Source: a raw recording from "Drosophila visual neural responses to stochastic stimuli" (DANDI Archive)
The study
The authors use two-photon imaging of the optic lobe of living fruit flies viewing visual stimuli, and alter ion channel expression in single cell types of the motion-detection circuit, to ask how the timing of excitatory and inhibitory inputs relates to the speed tuning of the direction-selective T4 (light edge) and T5 (dark edge) cells.

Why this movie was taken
It is one of many recordings across genotypes, not chosen for what it shows. By its label (T4T5_GC6f_Mi4) this female is a genetic control: Mi4 driver, no manipulation. T4 and T5 express GCaMP6f (brighter when calcium rises). Left: fluorescence, fixed contrast. Right: dF/F against each pixel's 25th percentile in this clip, -62.8% (black) to +469.0% (white), dim pixels damped. The clip is the first 780 of 12762 raw frames, 4 averaged per frame: 195 frames, 0 to 59.69 s at the stated 13 Hz (the series header says 3 Hz, taken to be an error). What was shown during the clip, and when, is not stored. Smoothed by 1 px, enlarged 2x; scale not recorded; the picture may be rotated or mirrored. Frames appear already motion-corrected, so black margins and jumps can occur (13 raw frames moved back). Horizontal stripes or uniform background flicker are probably stray stimulus light. Bleaching is not corrected.

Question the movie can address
Does T4/T5 calcium signal change during this minute, and if so where, when and for how long?

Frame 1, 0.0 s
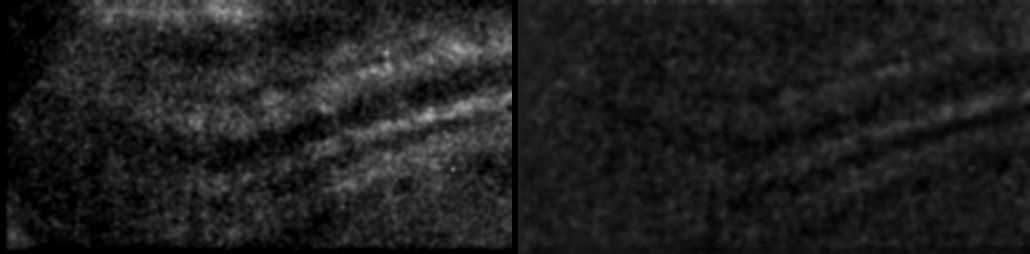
T4 and T5 are the first strongly direction-selective neurons in the fly's motion pathway, and here their GCaMP6f reports calcium in processes packed into layered neuropil. From other work, T4 dendrites lie in medulla layer 10 and receive light-edge signals, while T5 dendrites lie in the first lobula layer and receive dark-edge signals. Four subtypes of each send axons to four lobula plate layers, one per preferred direction. Each cell combines excitation and inhibition arriving from neighbouring points with different delays, so motion in the preferred direction depolarises it and opens calcium channels. Mi4 supplies T4 with GABAergic inhibition from one side of its receptive field. In this control Mi4 is unmanipulated, so the minute should sample normal T4/T5 activity.

At the start the cells look close to rest. The labelled processes form several oblique bands separated by dark gaps, probably lobula plate layers of axon terminals, though the frame cannot assign subtypes or distinguish T4 from T5. dF/F is low almost everywhere. Faint ridges follow two or three bands, but a dark line runs beside the clearest one, so a slight tissue displacement could explain them as well as weak calcium. No layer is clearly responding yet.

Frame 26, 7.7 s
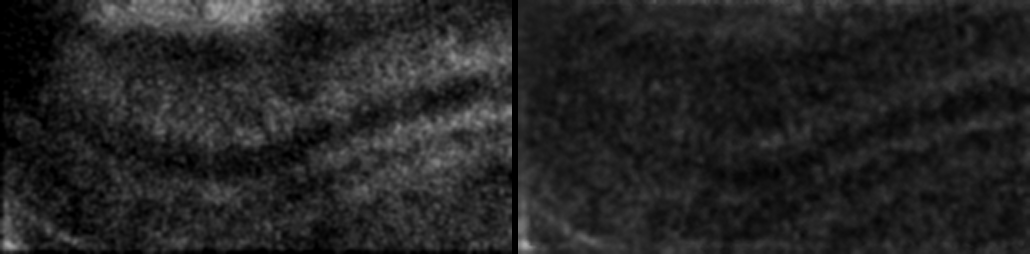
T4 and T5 stay near their resting calcium level through most of these first eight seconds. A weak brightening comes first: from 0.3 s the bands far from the rounded end are roughly a fifth to a third brighter than their later resting level, and this fades by about 2.5 s. Because the first view lacks it, it may be a small response to the recording or display starting rather than simple bleaching, but it is too weak and diffuse to be sure. From about 2.5 to 7.4 s no layer holds a raised signal. The faint ridges at 7.4 and 7.7 s follow band edges and are paired with dark lines, which favours small brain movements over calcium entry.

A thin curved process then appears in the corner of the field at 7.7 s. The brain has shifted very little and the bands keep their usual pattern, so a new imaging depth explains this poorly; it is probably the first calcium entry of a response, in neurites separate from the main bands. Quiet terminals before this would fit little preferred-direction motion reaching these cells, but cannot be read as an effect of inhibition.

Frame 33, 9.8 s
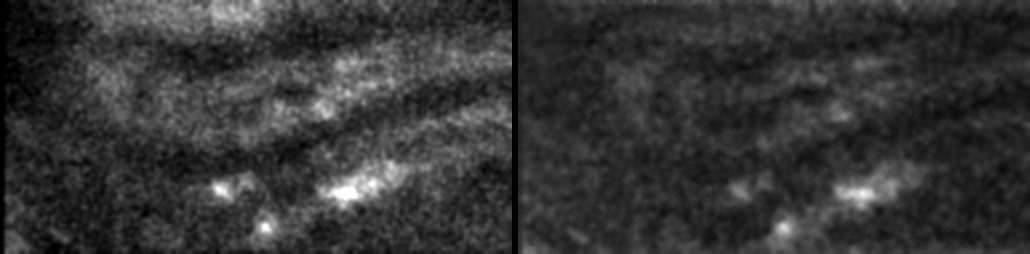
A group of T4/T5 processes now takes up calcium, the first strong response of the clip, and it begins as the display seems to brighten. From about 8 s the background rises by nearly the same amount in bright and dim tissue alike, which calcium would not do; it is probably stray light from a screen filling with light. A light edge entering the view would excite mainly T4, though the frames cannot separate T4 from T5.

The order of sites fits such an edge. The corner process peaks at 8.0 s and is weak by 9.5 s. The rounded end of the broad band is raised from 8.3 s to about 9.5 s. In the lowest band one small spot flickers from 8.3 s, three patches are bright by 9.2 s, and the largest, an elongated stretch farther in, peaks at 9.8 s. The dark gap hardly moves and no dark line pairs with the patches, so slip explains this poorly. Because T4/T5 terminals are retinotopic and sorted by preferred direction, a staggered advance like this would arise as a moving edge excites different cells in turn. The slow climb of the elongated stretch, over about a second, fits sustained depolarisation opening calcium channels.

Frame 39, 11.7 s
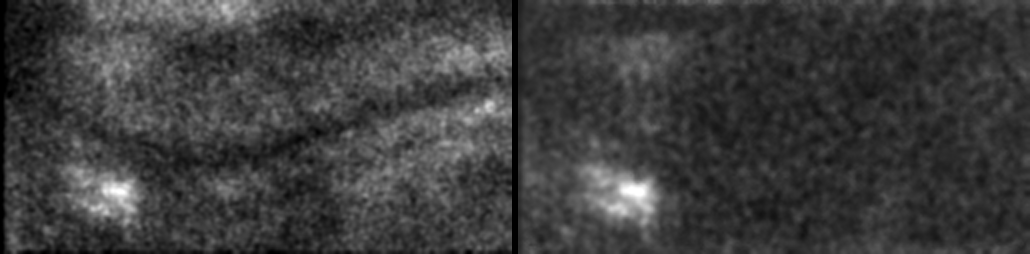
The first T4/T5 group returns toward rest while another, farther along the same side of the neuropil, begins a stronger response. The two small patches fade first, by about 10.5 s, and the elongated stretch follows, mostly gone by 11.1 s. Falling over roughly a second fits calcium being pumped out once excitation ends, with GCaMP6f's own unbinding slowing the decline.

From 10.8 s the outermost processes, around the rim beyond the rounded end of the broad band, light up. The bright site shifts inward below the rounded end through 11.1 and 11.4 s, then becomes a large, clumpy patch at 11.7 s, the strongest signal so far. The rounded end itself brightens at 11.4 s, just after the rim, and is already dimming at 11.7 s. The dark gap between bands stays roughly in place, so sideways slip cannot account for this. Successive retinotopic neighbours excited by a moving edge probably could, and the background is still climbing steeply, as if the screen were filling with light. The bands also blur, so a depth shift may add some new processes.

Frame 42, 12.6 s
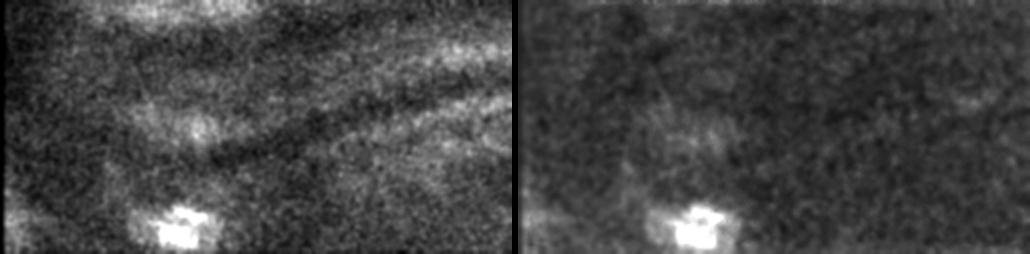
The strong response now travels through the T4/T5 array, as new processes take up calcium while those just excited return toward rest. The clumpy patch condenses into two intense spots at 12.0 s. By 12.3 s activity has moved inward along the neuropil, leaving only a fading trail, and at 12.6 s the new site is still bright while the trail is nearly gone. Each group is therefore active for well under a second or so, and the site advances by about a patch width.

Across the dark gap, the broad band carries a weaker patch that moves the same way, nearly in step. The gap itself shifts much less, so brain movement cannot explain the advance, though paired ridges at 12.0 s show some slip. This strengthens the idea of a stimulus crossing neighbouring receptive fields, probably mapped in register in two layers. The weaker side may be less well matched to the motion direction, but that is a guess.

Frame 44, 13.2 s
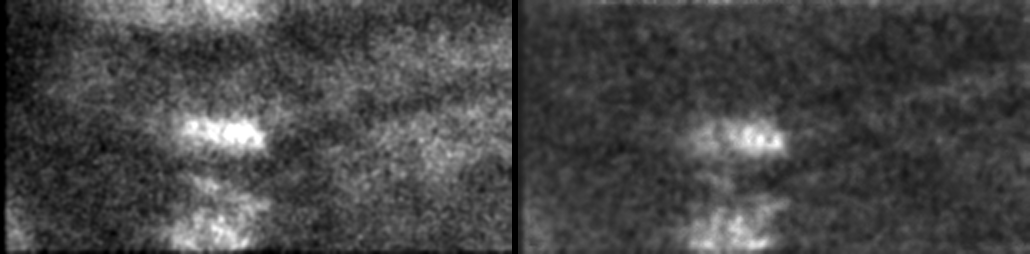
The broad band now joins the response strongly: a stretch of T4/T5 processes beside the dark gap, only weakly active at 12.6 s, fills with calcium by 12.9 s. By 13.2 s its outer part is fading while the inner end stays bright, so activity keeps moving inward along the band. Meanwhile the group across the gap, so intense before, breaks into a dimmer cluster slightly farther in and falls steeply by 13.2 s.

Strength has therefore passed from one band to the other at about the same position along them, which weakens my earlier guess that the broad band was simply less well matched to the motion. If these are lobula plate layers, a change in motion direction over the same part of visual space could explain the handover, but so could slightly offset receptive fields. A small spot between the bands flares at 12.9 s and fades, perhaps a neurite crossing the gap. The bands blur at 13.2 s, so movement may exaggerate the decline, but cannot easily produce the selective, strong rise.

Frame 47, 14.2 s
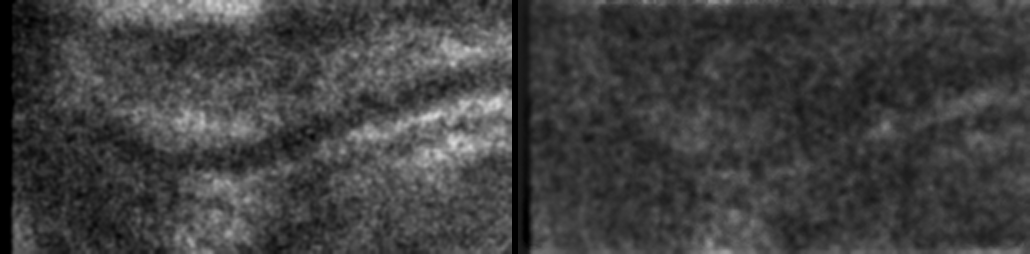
The strong T4/T5 response now ends, but the excited terminals do not return fully to rest. The broad-band patch drops by almost half by 13.5 s and to about a quarter of its peak by 14.2 s, while the group at the edge of the field falls to less than a fifth. A diffuse signal just below the dark gap fades more slowly. No comparable group takes over. Loss of strong excitation followed by calcium clearance, at a pace GCaMP6f can follow, fits the steep part; the remainder suggests some calcium is still entering. The bands sharpen again while the patches stay dim, so blur alone cannot account for the fall, though a depth change around 13.5 s may exaggerate the first drop.

The inward advance also stops, and the background has levelled off, as if the screen were now fully lit. A light edge has therefore probably finished crossing, although the stimulus record itself is missing. Small spots along the thin band at 13.5 s appear as that band comes into focus and most fade by 13.8 s; the ridge there at 14.2 s is similarly doubtful.

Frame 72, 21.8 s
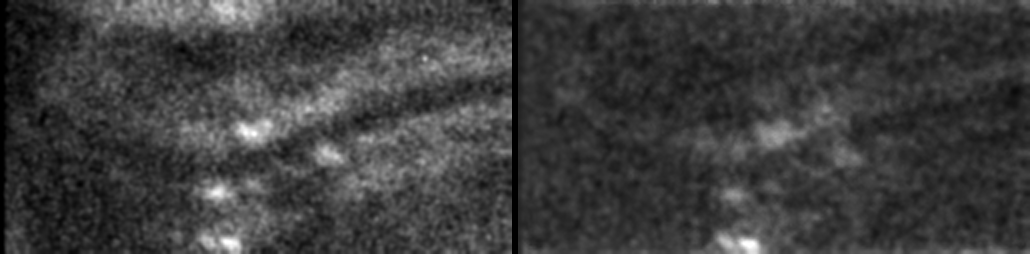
Most T4 and T5 processes rest for about seven seconds, but a stretch of the broad band beside the dark gap keeps a weak signal, and then a new response starts at several sites. From 15.4 to 20.6 s that stretch averages about 15% of its 13.2 s peak, while neighbouring neuropil is at rest. The background stays high meanwhile, so the screen is probably still bright; these terminals may receive weak steady drive, perhaps in T4, but neither the drive nor the cell type can be seen. The thin ridge at 16.6 s is more likely movement.

Between 21.5 and 21.8 s, compact spots brighten in the broad band, directly across the dark gap, and in two places farther below it, the strongest at the edge of the field. The gap stays in place, so this is calcium entry into small groups of terminals. The background starts to fall about now, fairly evenly over the field, as if the screen were darkening. A dark edge entering the view would excite mainly T5, so many cells now responding are probably T5. Both sides of the gap are active together, as expected if two layers map the same part of visual space.

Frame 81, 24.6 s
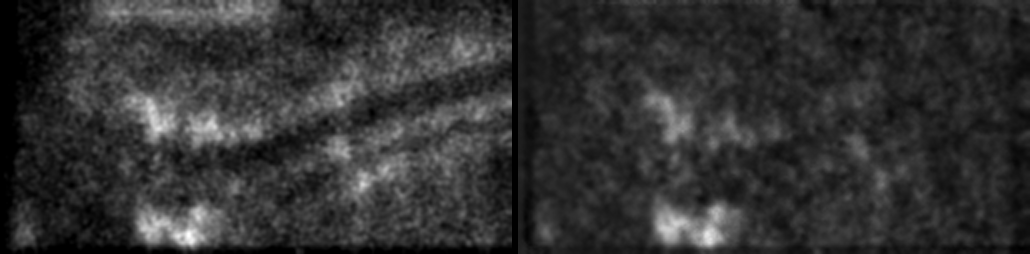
The T4/T5 response advances inward, fades, then starts again at the outer end. At 22.2 s calcium spreads along the broad band, and by 22.8 s the bright stretch lies farther in, matched across the dark gap by a second cluster. The outer spots dim and are gone by 23.4 s; the inner groups weaken by 24.0 s but remain visible. The near-parallel advance on both sides supports an edge crossing receptive fields mapped in register. Movement carries part of the edge group out of view at 22.8 s. The background keeps falling overall, so this is probably a dark edge crossing the view, exciting mainly T5.

A second wave follows. The outermost processes, curving around the rim beyond the rounded end, brighten at 23.4 s and the active part shifts along them. By 24.6 s they are nearly dim, and the rounded end and a patch below it light up strongly. The same rim was active just before the stronger sweep near 11 s, also as that sweep began, so these processes probably belong to the map's outer edge, reached first by an inward sweep. The corner process that led the first response at 8 s stays dark this time, perhaps because it answers light increases only.

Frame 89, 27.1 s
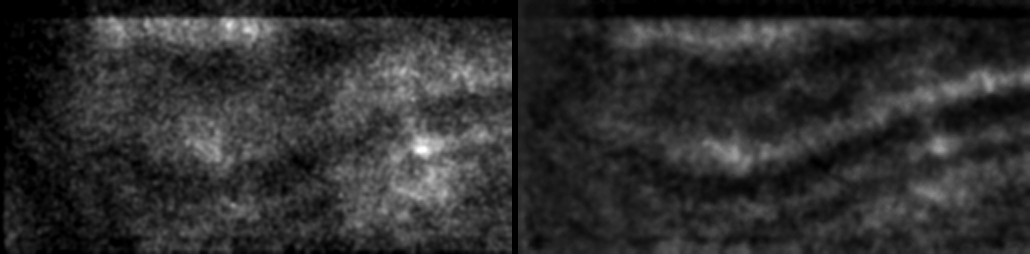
This T4/T5 response moves inward on both sides of the dark gap and reaches terminals much farther in. By 25.5 s activity in the broad band has left the rounded end and gathered into a compact patch, while the lower group shifts the same way, which supports an edge crossing receptive fields mapped in register. The lower group then falls quickly, but the broad-band patch stays at the same place, weaker, until 26.8 s, so its terminals may get longer or repeated excitation.

At 25.8 s a thin process lights up perpendicular to the bands, just below the gap. It could be an axon running between layers, which makes my earlier guess of a crossing neurite more plausible, though focus also changes.

The sweep then continues. Spots on the thin band farther in brighten from 26.5 s while the bands are sharp, and peak between 26.8 and 27.1 s, with a weaker rise in the inner broad band opposite them at 26.8 s. They are compact and stay with their band through the shift at 27.1 s, so this is probably real calcium entry; only the long ridge paired with a dark line is movement. The background is nearly down to its early low level, fitting a dark edge near the end of its crossing.

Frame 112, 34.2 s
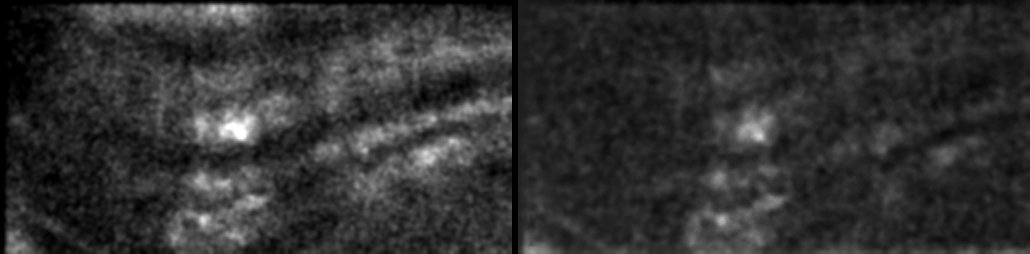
T4 and T5 rest for about four seconds, then respond again as the display seems to brighten. The broad-band patch and inner spots of 27.1 s are gone by 28.3 s. Only a small spot below the dark gap stays slightly raised then, and by 29.5 s it too has faded, leaving faint ridges that slight movement could explain. The background is low throughout, so the screen was probably dark.

From 32.3 s the background climbs and the corner process lights up first, with the bands still sharp, just as it led the first response at 7.7 s. It again marks the start of brightening, so these neurites probably respond to light increases. The rounded end of the broad band follows by 32.9 s, when the brain shifts, and a group at the field edge is bright by 33.5 s. Small patches on the inner bands, weak but present from 33.2 s, probably also take up calcium.

At 34.2 s, with the bands sharp, an intense broad-band patch lies farther in, and several clusters glow across the gap, probably small groups of terminals. Their near-alignment again fits receptive fields mapped in register. With sites at both ends active, the direction of travel cannot yet be told.

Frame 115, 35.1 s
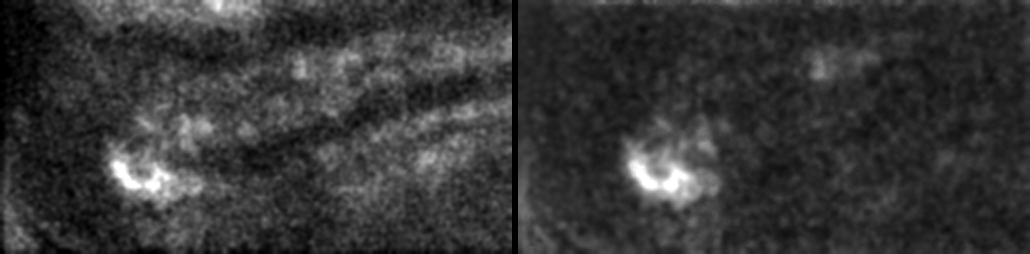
The T4/T5 response now runs the other way, outward toward the rounded end, and strength passes from the broad band to a strip just across the dark gap. At 34.5 s calcium climbs steeply in a compact cluster just below the gap as the broad-band patch spreads outward. By 34.8 s the broad band is fading and the lower cluster has become a wide, intense stretch. At 35.1 s the brightest processes are farther out still, forming a crescent around a dark core, perhaps terminals curving around the end of the gap. The brain shifts little over these views, so movement cannot explain the advance.

The background is rising, as it did during the inward sweep near 12 s, so a light edge is probably crossing in the opposite direction. The strip now responding lies immediately beside the gap and answered the inward sweep about five times more weakly. The strip nearer the edge of the field, which led that earlier sweep, gives less than half its earlier response. This is what terminals with opposite preferred directions in neighbouring layers would do, most likely two T4 subtypes, though the layers themselves are not labelled. The weak new patch farther in along the broad band appears as the bands refocus, so it is uncertain.

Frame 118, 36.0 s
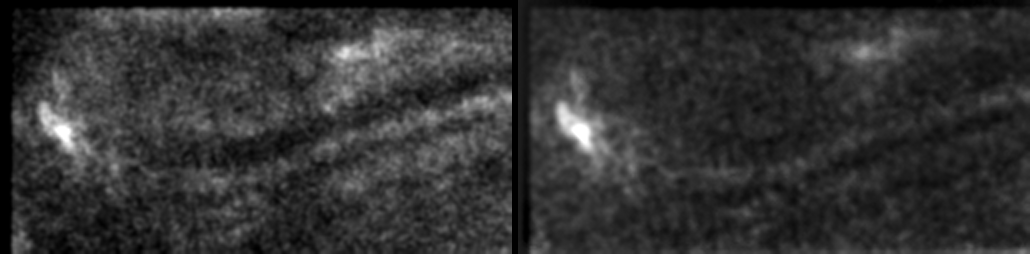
The T4/T5 response continues outward and curves around the rounded end of the broad band, with new processes taking up calcium as those just excited recover. The crescent dims to a diffuse remnant by 35.7 s, while a process that first extended beyond it as a weak outer spur at 35.4 s becomes the brightest site. By 36.0 s this outer process is intense, a faint branch continues past it, and the crescent has nearly returned to rest. The brain shifts too, making the long paired ridges at 35.4 s, but the active site moves farther than the dark gap does. This fits the stimulus reaching successive receptive fields at the edge of this retinotopic map.

The broad-band patch farther in, which I called uncertain, persists through these changes of position and focus, so it is probably a real response. It strengthens by 35.4 s and spreads slightly inward, away from the outward sweep. Two moving edges, or an expanding pattern, could drive such separate groups, but that is a guess.

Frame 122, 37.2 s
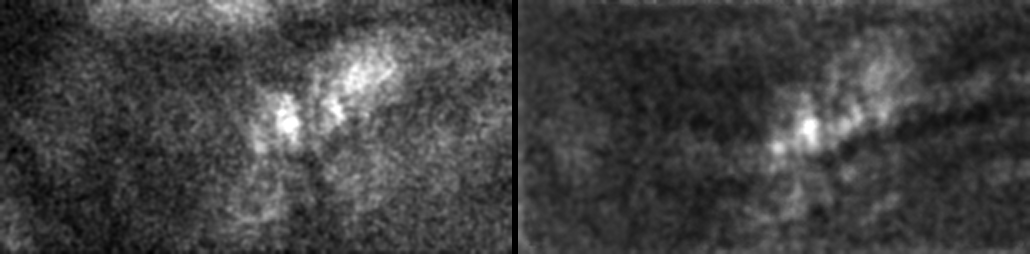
The outward T4/T5 sweep ends at the rounded end while a second response builds farther in along the broad band. The outer process loses most of its calcium signal by 36.3 s and leaves only a weak remnant by 36.9 s, fitting a stimulus that has left these cells' receptive fields. The inner broad-band patch stays modest until 36.6 s, then fills toward the dark gap, with a small hot spot at its edge at 36.9 s. By 37.2 s an intense cluster has appeared farther out along the band, the original patch is still raised, and weaker groups glow across the gap.

The brain shifts and blurs at 37.2 s, and the dark line beside the band shows some slip, but the new cluster far outshines the resting band, so calcium entry is likely. The slight inward spread I noted earlier did not continue; activity now extends outward, perhaps as another edge follows the first, though that is a guess.

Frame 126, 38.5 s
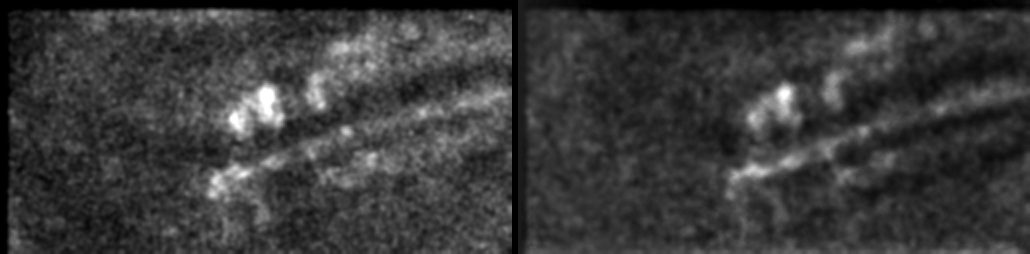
T4/T5 calcium peaks in the broad band and then falls first at the inner end, while the outer sites hold their place. By 37.5 s the original inner patch and two clusters farther out are all intense, and two weaker groups glow across the dark gap. The inner patch falls steadily, to about half its peak by 38.2 s and a third by 38.5 s, while the outer two clusters are nearly steady until 38.2 s and still strong at 38.5 s. This order fits the outward progression suggested at 37.2 s. The second or so of activity at fixed sites suggests sustained or repeated excitation. The background levels off at about 37.5 s, so the screen has probably finished brightening; these terminals may be held active by a slow end to the sweep or by steady light, but the movie cannot say which.

The clusters are separate and compact, so each is probably the terminals of one or a few neighbouring columns. At 38.5 s the imaging plane shifts and the thin band comes into sharp focus, so its long ridge is not a convincing response. The group across the gap dims by roughly 40% in the same step but is not lost, and the focus change may account for part of that.

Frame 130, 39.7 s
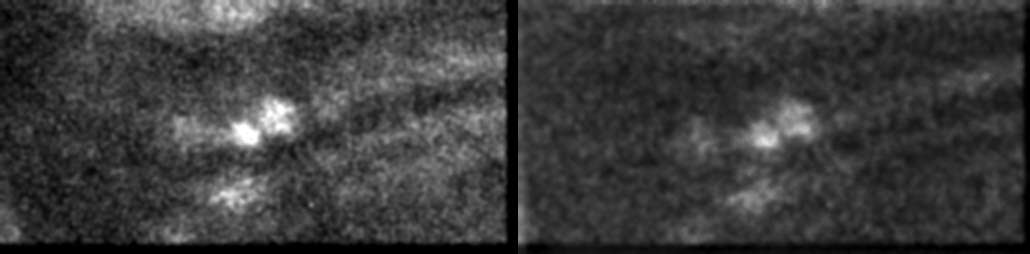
A small set of T4/T5 terminals stays excited, and late in the interval the response begins to spread outward. The two outer broad-band clusters have now been bright for about two and a half seconds, far longer than GCaMP6f alone would hold a signal after a brief event, so calcium must still be entering. Their dip at 38.8 and 39.1 s comes with blurred bands, so focus may explain it as well as a pause in excitation. By 39.7 s both are strong again, and a weaker patch appears beside them toward the rounded end, probably neighbouring receptive fields. The background has been level since about 37.5 s, so no further brightening of the screen accompanies this second rise.

The group across the dark gap stays raised throughout, at about half to two thirds of its earlier peak, and recovers slightly at 39.7 s with the broad-band clusters, so the two sides are probably still driven together. The inner cluster, in contrast, is near rest by 39.1 s and does not return, which fits real recovery there, although the brain has shifted and its bands remain soft.

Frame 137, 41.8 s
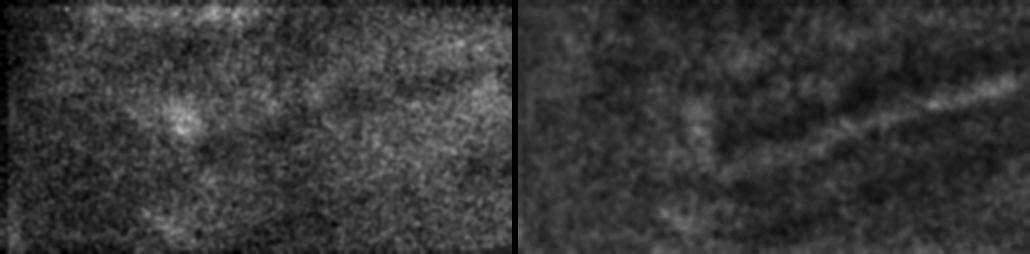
The long T4/T5 response ends, with the excited terminals back near resting calcium within about a second. Both broad-band clusters and the group across the dark gap are still raised at 40.0 s, drop abruptly by 40.3 s and show almost no excess signal at 40.6 s. The brain also shifts and blurs at 40.3 s, which probably exaggerates the first step. By 41.2 s the bands are sharp and the signal is still flat, so excitation has really stopped and calcium has been cleared. The weaker patch toward the rounded end fades with the others, so the outward spread I suggested at 39.7 s did not develop.

At 41.8 s a compact spot brightens near the rounded end, with a fainter patch below it. The long ridges at 41.5 and 41.8 s are movement, but the spot stands out from blurred neighbouring bands, so a few terminals may be starting a new response. One displaced view cannot settle this.

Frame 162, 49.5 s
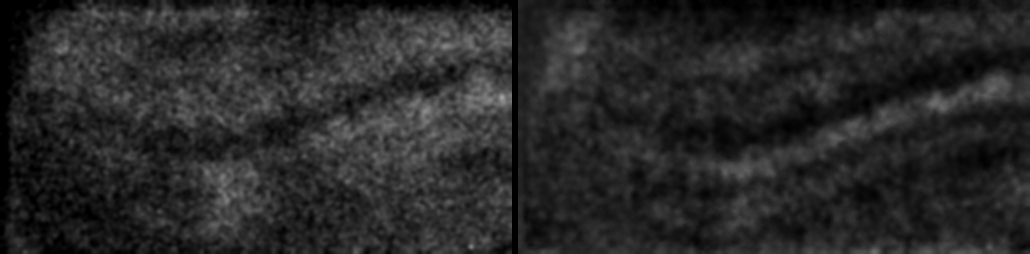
T4 and T5 respond weakly for some seconds, then a strong response runs outward around the rounded end. The spot of 41.8 s fades within about a second, and only a weak signal in the broad band beside the dark gap persists, about an eighth of that stretch's strongest response, while the background stays high. It resembles the weak hold seen from 15 to 20 s, which supports a link with a bright screen.

From 45.5 s patches brighten far along the inner bands on both sides of the gap. Activity then travels outward: the broad band and groups below it by 46.5 to 47.1 s, a patch beneath the rounded end by 47.4 to 47.7 s, and the outermost process from 48.0 to 48.9 s, each earlier site dimming as the next rises. The path closely follows the outward sweep of 34 to 36 s. The background now falls instead of rising, so a dark edge is probably moving in that same direction and exciting mainly T5. T4 and T5 share layers, so similar paths for the two contrasts are expected.

A separate spot just below the gap brightens at 48.3 to 48.6 s and leaves a diffuse raised patch at 49.5 s, while the outer process is almost gone. The long paired ridges at 49.5 s are movement.

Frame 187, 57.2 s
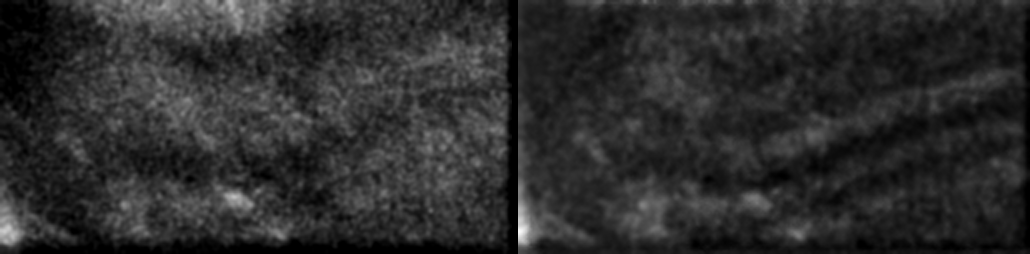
T4 and T5 finish a slow, local response, rest for about five seconds, and then begin another. The group of terminals just below the dark gap, already raised before 49.5 s, climbs through 50.2 s and peaks at 50.8 s, with a weaker spot facing it in the broad band. The bands are sharp at the peak, so this is calcium entry rather than slip, and the pairing across the gap again fits receptive fields mapped in register. The signal then falls by more than half within 0.6 s, and both sides are at rest by 52.0 s. Excitation here therefore lasted about three seconds in all, building gradually while the background completed its fall, as if a dark edge were finishing its crossing.

From 52.3 to 56.0 s no group holds a raised signal and the background is low; faint ridges follow band edges and are probably movement.

At 56.6 and 56.9 s the background rises and the corner process brightens while the bands are still sharp, as it did at the start of both earlier brightenings. By 57.2 s small spots also stand out below the gap, though the bands have blurred and shifted. Renewed calcium entry is likely, probably driven by a light edge entering again.

